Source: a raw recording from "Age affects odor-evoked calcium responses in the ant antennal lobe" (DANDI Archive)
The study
The authors image odour-evoked calcium in the antennal lobe of living clonal raider ants (Ooceraea biroi, line B) and ask whether odour coding differs between young, nurse-like ants (about two weeks) and older, forager-like ants (about two months). Ants received five general odorants and two alarm pheromones at 3% or 48%, or paraffin oil solvent.

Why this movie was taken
It is one recording of that collection, not chosen for what it shows: an 18-day-old worker given 48% 4-methyl-3-heptanone (alarm pheromone), triggered from 2.4 to 7.4 s. Two-photon GCaMP6s reports calcium in Orco-positive olfactory sensory axons in the glomeruli. Right antennal lobe; up is lateral, right is anterior. Top row: mean of 4 planes 25-70 µm deep; bottom row: 85-130 µm; other glomeruli are missed. Left: fluorescence, contrast set separately per row. Right: dF/F against the first 3 volumes (dark grey none, brighter a rise, black -25% or lower), smoothed. 40 volumes, 1.21 s apart, 0 to 47.18 s; 0.385 µm per pixel. Planes are aligned in x and y only: depth shifts can give flicker or bright and dark mottling, and bleaching slow dimming; neither is corrected.

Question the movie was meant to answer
Does fluorescence in the glomeruli change around the odour stimulus, and if so where, when and for how long, as distinct from motion or bleaching?

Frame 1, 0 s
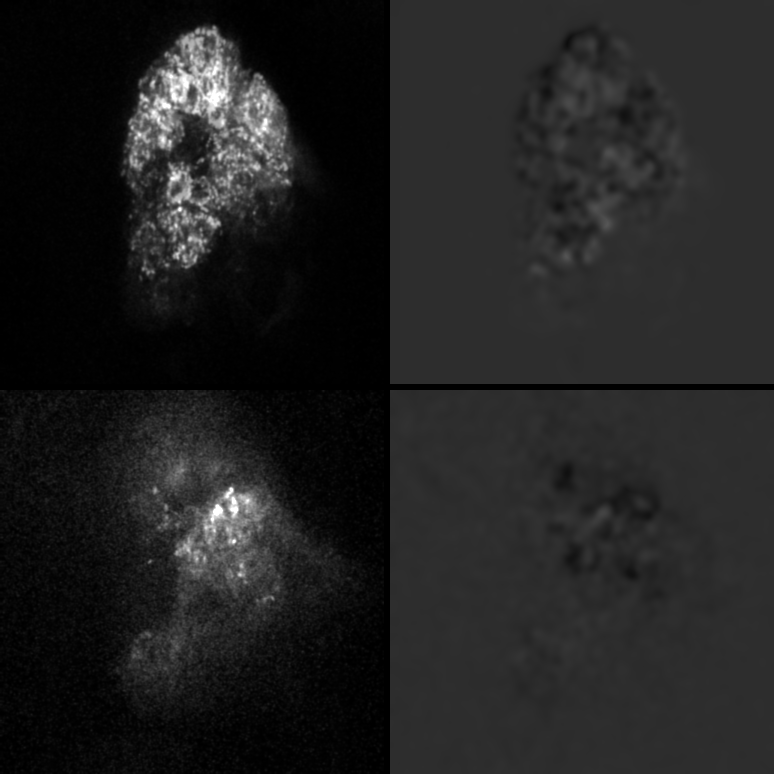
The right antennal lobe of this worker is at rest, before odour: its sensory axons hold baseline calcium and no glomerulus stands out as active. Olfactory neurons in the antenna, each generally expressing one odorant receptor with the co-receptor Orco, send axons here, and axons sharing a receptor typically converge on one glomerulus, where they synapse onto projection neurons and local interneurons. GCaMP6s reports only the axons, so it shows the input to the lobe rather than its output. Odour binding opens receptor-Orco channels, and the resulting spikes admit calcium at the terminals.

In the shallower planes, axon terminals fill closely packed glomeruli around a core with little label, probably neuropil or tracts lacking these axons. Deeper, signal is weaker, with bright puncta in one cluster and a faint, rounded glomerular region toward the medial-posterior side; scattering probably contributes to the dimness.

The dF/F mottling mixes small rises and falls without following whole glomeruli, as expected from noise or slight depth shifts rather than firing. The coming 4-methyl-3-heptanone tests which inputs detect an alarm pheromone. Earlier work in this species found that alarm pheromones activate few glomeruli, so a localized, sustained rise would be the convincing response.

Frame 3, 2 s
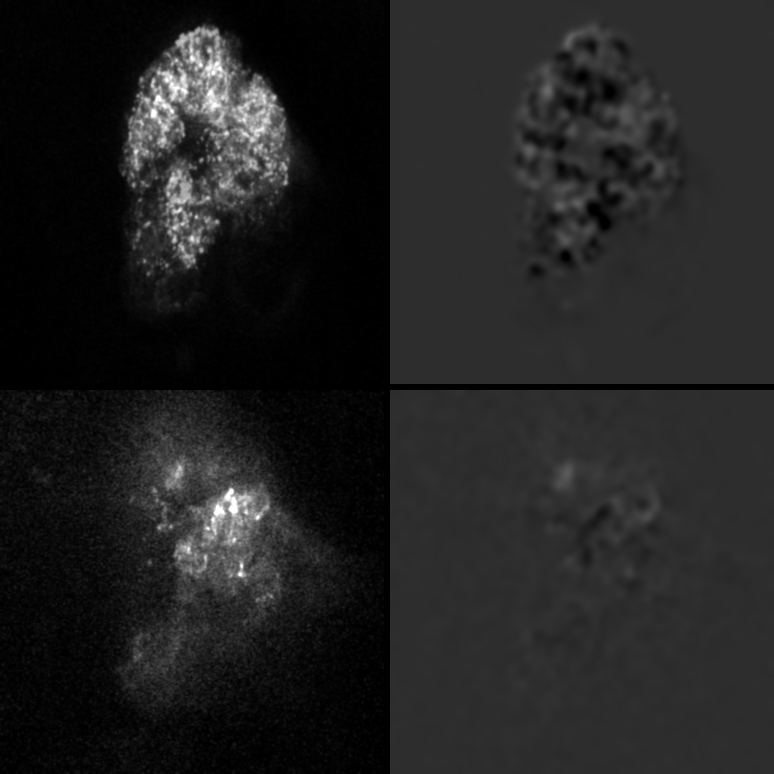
The lobe has moved rather than responded. The odour trigger falls at about the start of this volume, so the pheromone has had little time to reach the antenna, open receptor-Orco channels and drive calcium into the axon terminals. Between 1 and 2 s the shallow glomeruli change their internal texture, their rims blur and the weakly labelled core narrows, while small rises and falls lie side by side across the lobe. Calcium entry should brighten whole glomeruli without redrawing them, so a different depth of tissue is probably being sampled, perhaps because muscle contraction or haemolymph pressure shifted the brain.

One small deep patch, lateral-posterior to the bright puncta, brightens. It could be an early input, but neighbouring deep glomeruli also sharpen, so movement explains it equally well unless the rise persists.

This shifted volume also belongs to the dF/F baseline, so some of the mottling at 0 s is probably its inverse rather than noise at rest.

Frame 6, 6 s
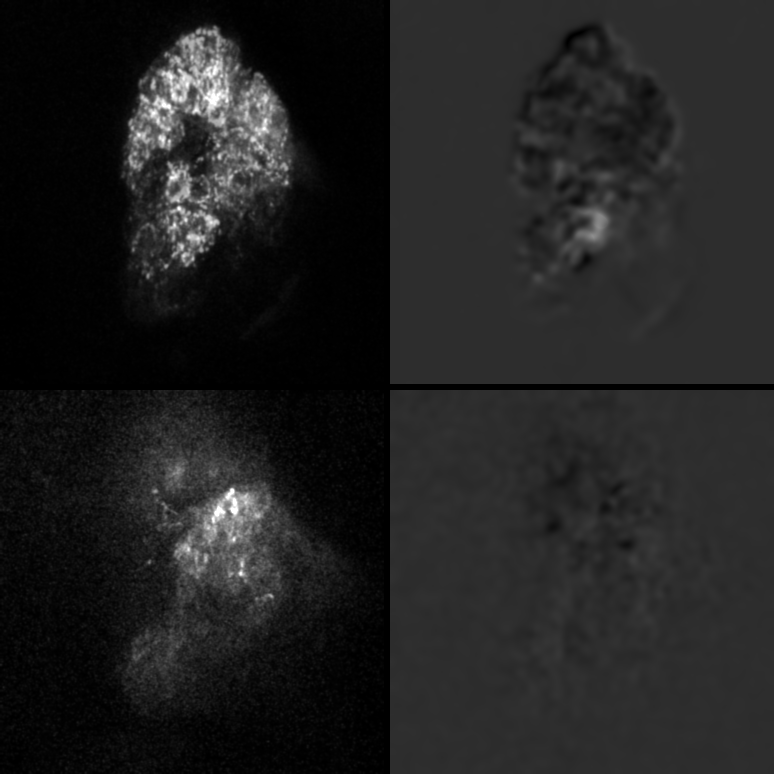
The lobe moves again as the pheromone is delivered, and a rise in its shallow medial part is more likely tissue returning than an odour response. Axon terminals along the anterior side of the medial glomerular cluster brighten slightly by 5 s and clearly by 6 s, roughly 3-4 s after the trigger. That delay would suit odour travel to the antenna, calcium entry into terminals whose receptor detects 4-methyl-3-heptanone, and the GCaMP6s rise time.

But at the same moment the pale core reopens, glomerular outlines sharpen and the mottling subsides, so tissue has come back near its starting depth. The patch had read well below baseline while the lobe was displaced, and the same edge also brightens and darkens by tens of percent when this ant is given only paraffin oil. A bright edge crossing the sampled planes therefore explains the rise better, although a small input beneath it cannot be excluded. The abrupt, broad dimming of the lateral glomeruli also suits movement better than bleaching or inhibition.

The small deep patch noted at 2 s persisted to 5 s but faded with this shift, so it was probably movement.

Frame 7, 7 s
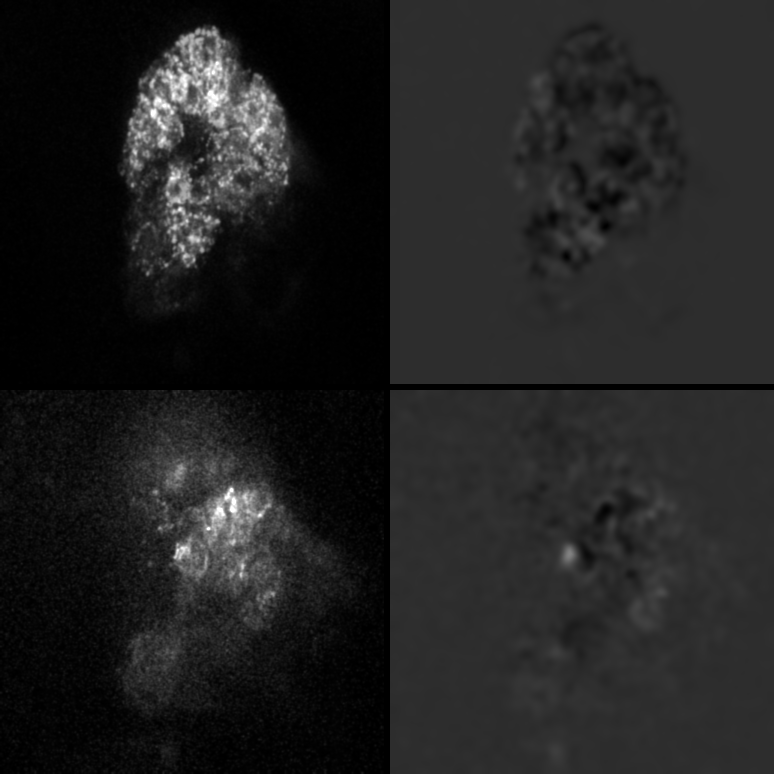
Two groups of olfactory axons begin to brighten together, about 5 s after the pheromone trigger and just before it ends, giving the first good candidates for odour-evoked calcium. In the deeper planes, terminals at the posterior edge of the main glomerular cluster rise by more than half in a compact patch, medial to where the 2 s patch lay. In the shallow lobe, a fainter rise of about 10% appears over a rounded patch at the posterior-lateral edge. Both appear within one volume while most of the shallow lobe is unusually close to its starting view, with little mottling, so a new depth of tissue is not the simplest explanation. Receptor-Orco channels opening in neurons tuned to 4-methyl-3-heptanone would load their terminals with calcium in this way.

The medial rise seen at 6 s largely collapses in the same volume, although the odour is still on. Calcium clearance plus the slow decay of GCaMP6s should leave a fading glow of the same shape, but the terminals are rearranged and only a faint remnant survives among dark spots, so that rise was mostly movement.

The deep cluster's outlines also change somewhat, and a rounded deep glomerulus on its anterior-medial side starts to show, so persistence through further shifts is the test for all these candidates.

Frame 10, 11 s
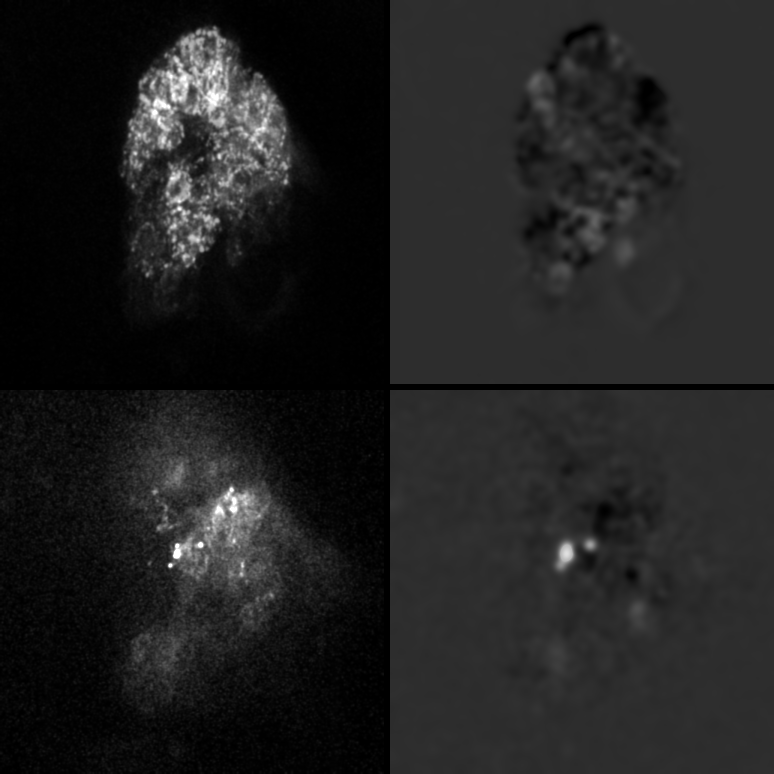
The olfactory axons that began to brighten at 7 s keep gaining signal after the pheromone trigger ends at 7.4 s, and probably carry the lobe's odour response. The deep posterior patch more than doubles by 8 s and is about 125% above baseline by 11 s, concentrated in a few intense puncta, with another just anterior joining at 8 s. The shallow posterior-lateral patch, roughly 9 µm across and probably one small glomerulus or part of one, is about 30% above baseline from 10 s. Both climb smoothly while the surrounding texture moves back and forth, and tissue with matching anatomy before 7 s lacked these rises. In this ant's other recording with the same odour, the corresponding two spots also brighten, whereas paraffin oil alone brightens neither lastingly. Prolonged rises need not mean drift: some odour responses in carpenter-ant lobes peak after the odour ends (PMC2841603). A displacement evoked by the odour remains possible.

A deep anterior-medial glomerulus is a weaker candidate: its rounded outline nearly doubles in signal at 8 s and is still raised, less strongly, at 11 s. The shape and timing fit an input, but it flickers with neighbouring outlines.

Elsewhere the lobe does shift. Its lateral rim and anterior-lateral glomeruli lose signal, two medial spots gain it, and the faint outline of another glomerulus emerges medially.

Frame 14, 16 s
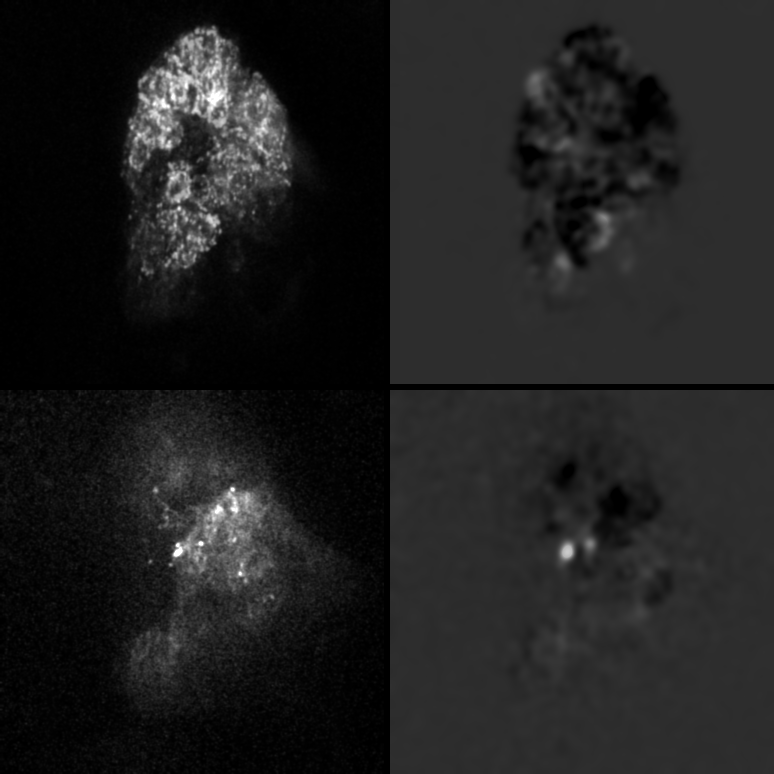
The two groups of axons keep their probable pheromone response almost 9 s after the trigger ended, even as the lobe shifts around them. The deep posterior puncta peak near 12 s and are still close to 90% above baseline at 16 s, while the shallow posterior-lateral patch stays about 30% up through the same volumes. Axon calcium outlasting the odour could reflect continued firing, pheromone lingering near the antenna or slow clearance.

Other shallow glomeruli behave differently. The medial cluster's rises and losses rearrange at 13 s and again at 16 s, when its anterior edge forms a bright crescent beside a dark posterior part and the faint medial outline weakens. A rise returning on that anterior side so long after odour supports movement as the cause of the 6 s event.

The deep anterior-medial glomerulus weakens, regains a ring-like outline at 15 s, then dims one volume later while staying above baseline, with a dark patch just lateral to it. It may hold a real but weaker input under motion.

Losses spread through the rest of the shallow lobe. Bleaching may contribute, but their patchiness and sudden deepening at 16 s point mainly to displacement rather than inhibition.

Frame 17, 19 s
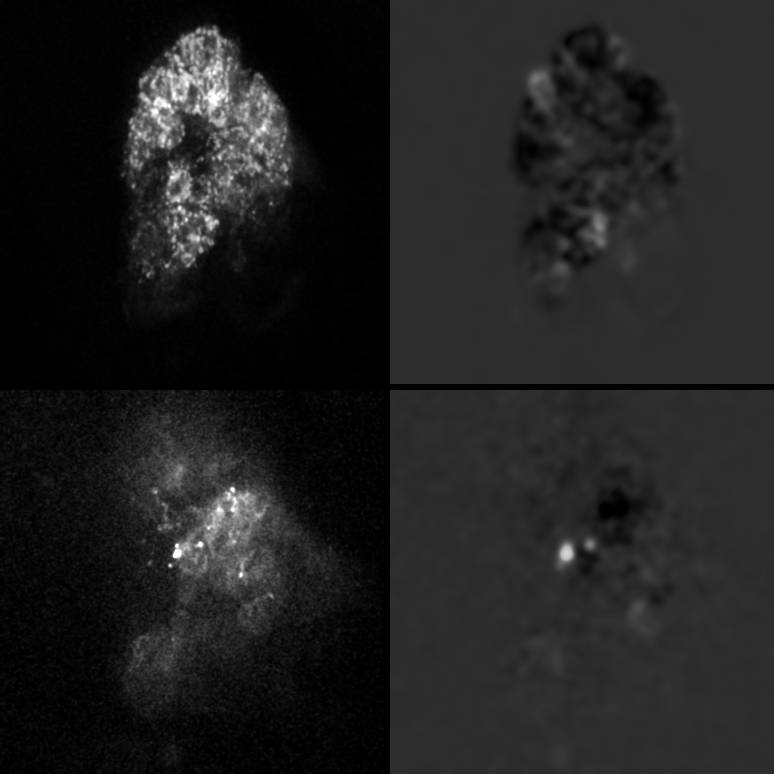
The probable pheromone response continues in the same axons about 12 s after the trigger ended, through small, reversible displacements of the lobe. The deep posterior puncta stay roughly double their starting signal and the shallow posterior-lateral patch about a third above it, with neither following the alternation around them. That independence favours calcium over a bright structure drifting through the sampled depth.

The broad losses in the shallow glomeruli ease within one volume at 17 s, too quickly for bleaching to explain them. On the anterior side of the medial cluster, the rise breaks into spots by 18 s, then strengthens again at 19 s, as movement would produce.

Deeper, the anterior-medial glomerulus regains its ring-like outline at 17 s and keeps a rise along its posterior-medial edge, while a posterior-lateral patch dims at 16 and 18 s but recovers toward baseline at 17 and 19 s. Such reversals suit a moving brain, perhaps driven by muscle or haemolymph pumping sampled too slowly to resolve, although the anterior-medial glomerulus has not returned to baseline and some input there remains possible.

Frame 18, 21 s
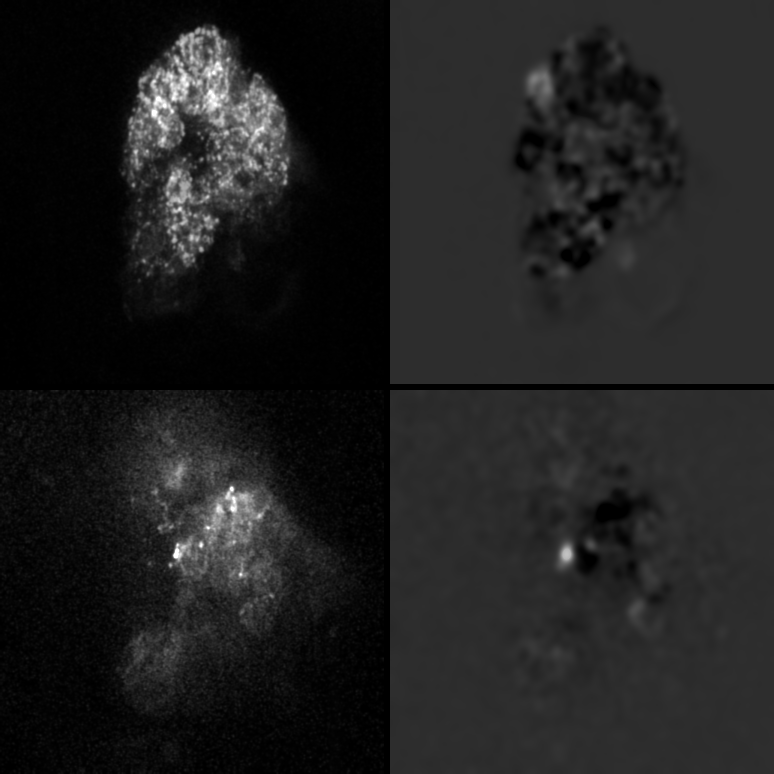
The probable pheromone response persists about 13 s after the trigger ended, although the lobe shifts again. The main deep puncta remain about twice their starting signal, only slightly reduced. Their anterior neighbour weakens as losses spread beside it but stays clearly raised; the two have brightened and declined in parallel so far, as axons driven by the same odour would. The shallow posterior-lateral patch also keeps its rise while its surroundings rearrange, which favours a lasting input over a passing shift.

The medial cluster, by contrast, again loses its apparent rise within one volume. On its anterior side, a bright patch of axon terminals at 19 s breaks into weak remnants between sharp losses, with a new dark band along its lateral border. At the shallow posterior edge, one glomerulus loses signal as a ring around a spared centre. Loss along an outline is what a displaced or resized cross-section would give, whereas falling calcium should dim the terminals more evenly.

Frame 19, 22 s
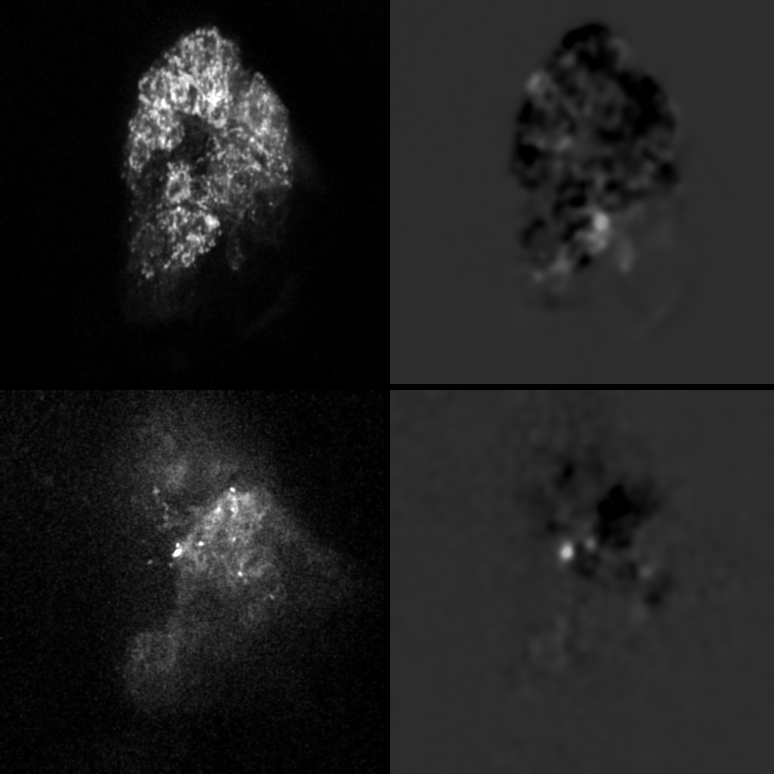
The lobe shifts to yet another depth nearly 15 s after the pheromone trigger ended, while its two likely responding sites dip only modestly. The deep posterior puncta remain nearly 80% above baseline and the shallow posterior-lateral patch, though smaller and dimmer, about a quarter above it. Their calcium may be declining slowly, but a dip that coincides with moving anatomy cannot date the decline.

Axon terminals along the anterior side of the medial cluster regain a strong rise within one volume, brightest in a compact spot at the cluster's anterior-lateral corner. As at 6 s, this comes as the weakly labelled core opens and glomerular outlines sharpen, so the rise probably recurs when a brightly labelled edge enters the sampled planes. Spontaneous firing in that spot is possible, but it would not explain the simultaneous losses in the lateral and anterior-lateral glomeruli.

Deeper, the anterior-medial glomerulus loses its outline and a posterior-lateral patch fades, while the rounded medial-posterior glomerulus becomes slightly better defined.

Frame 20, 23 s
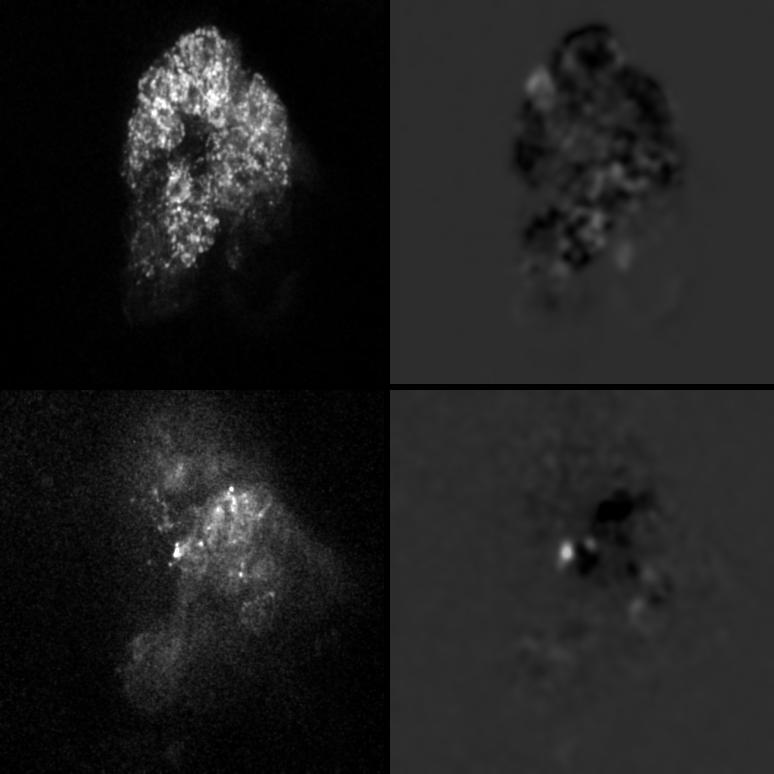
The probable pheromone response survives another shift almost 16 s after the trigger ended, while an unstable medial rise does not. The compact spot at the anterior-lateral corner of the medial cluster disappears within one volume, leaving a fine mosaic of weak rises and losses over redrawn terminals. GCaMP6s would normally leave a fading glow there, so a bright structure leaving the sampled planes explains it better than spontaneous firing.

The shallow posterior-lateral patch recovers to about a third above baseline, so its dip at 22 s was probably displacement and does not argue against sustained calcium. Losses in the lateral and anterior-lateral glomeruli ease at the same time, again too fast to be bleaching, while the most lateral glomerulus keeps a rim of loss.

Deeper, the posterior puncta still hold nearly twice their starting signal, now beside a sharper loss on their anterior side. A local shift probably adds to that contrast, but the puncta rose well before this loss deepened, so a shift alone does not account for them. A small rounded glomerulus emerges medial to the main cluster with only a slight rise, as expected when its outline drifts into view.

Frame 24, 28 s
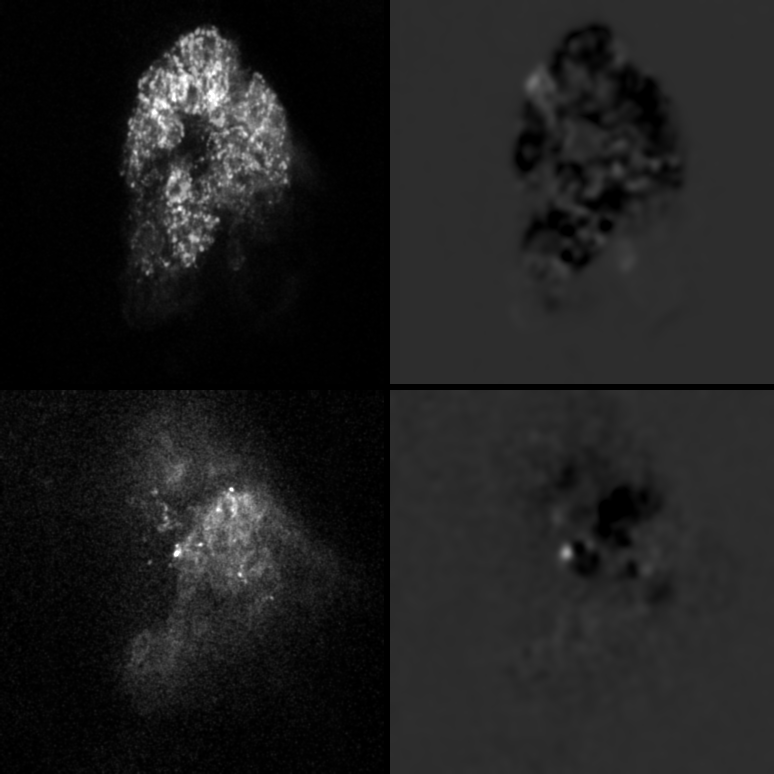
The deep axons' probable pheromone response is fading more than 20 s after the trigger ended. The posterior puncta hold near 90% above baseline to 25 s, then fall to about 60% by 28 s, below half of their peak. A waning calcium signal fits this gradual decline, though it is slower than GCaMP6s clearance alone would be, so firing or odour may have lingered. The shallow posterior-lateral patch stays about a third above baseline to 27 s and dips only slightly at 28 s.

The rest of the lobe settles for a few volumes, then shifts again. At 24 s the medial cluster loses its weak anterior rises, and a band of loss opens along its anterior-lateral border. That pattern, and the posterior glomerulus with a ring of loss around a spared centre, then hold almost unchanged to 27 s. The brain has probably rested at one displaced depth, since falling axonal calcium should dim whole glomeruli rather than their outlines.

By 28 s losses deepen in the shallow anterior-lateral glomeruli and spread across the deep cluster, whose small rounded medial glomerulus fades from view. The abrupt step suits displacement, though bleaching may add a slow background decline.

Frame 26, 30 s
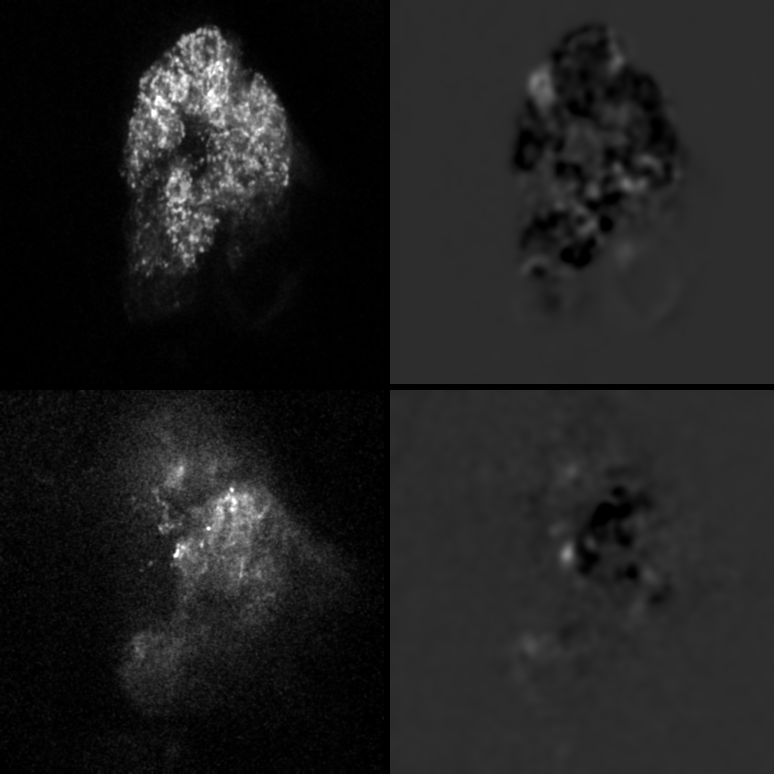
The two likely responding groups of axons remain raised about 22 s after the pheromone trigger ended, while the lobe moves back and forth through depth around them. The deep posterior puncta hold close to 60% above baseline as a small, reshaped spot. The shallow posterior-lateral patch strengthens again to about a third, so its dimming at 28 s was not a steady decay.

Losses in the shallow glomeruli ease at 29 s and deepen again by 30 s, with the posterior ring of loss softening and returning alongside them. Neither bleaching nor slow inhibition would reverse that quickly.

By 30 s a faint circular outline appears anterior to the medial cluster, resembling the one that came and went earlier. Only its rim gains signal, as expected when a glomerulus's edge enters the sampled planes; calcium entry should also brighten its interior.

Deeper, the posterior-lateral patch brightens and the rounded medial-posterior glomerulus gains a weak rise along its lateral-posterior margin. Such a late input is possible, but both rises are faint and coincide with redrawn anatomy.

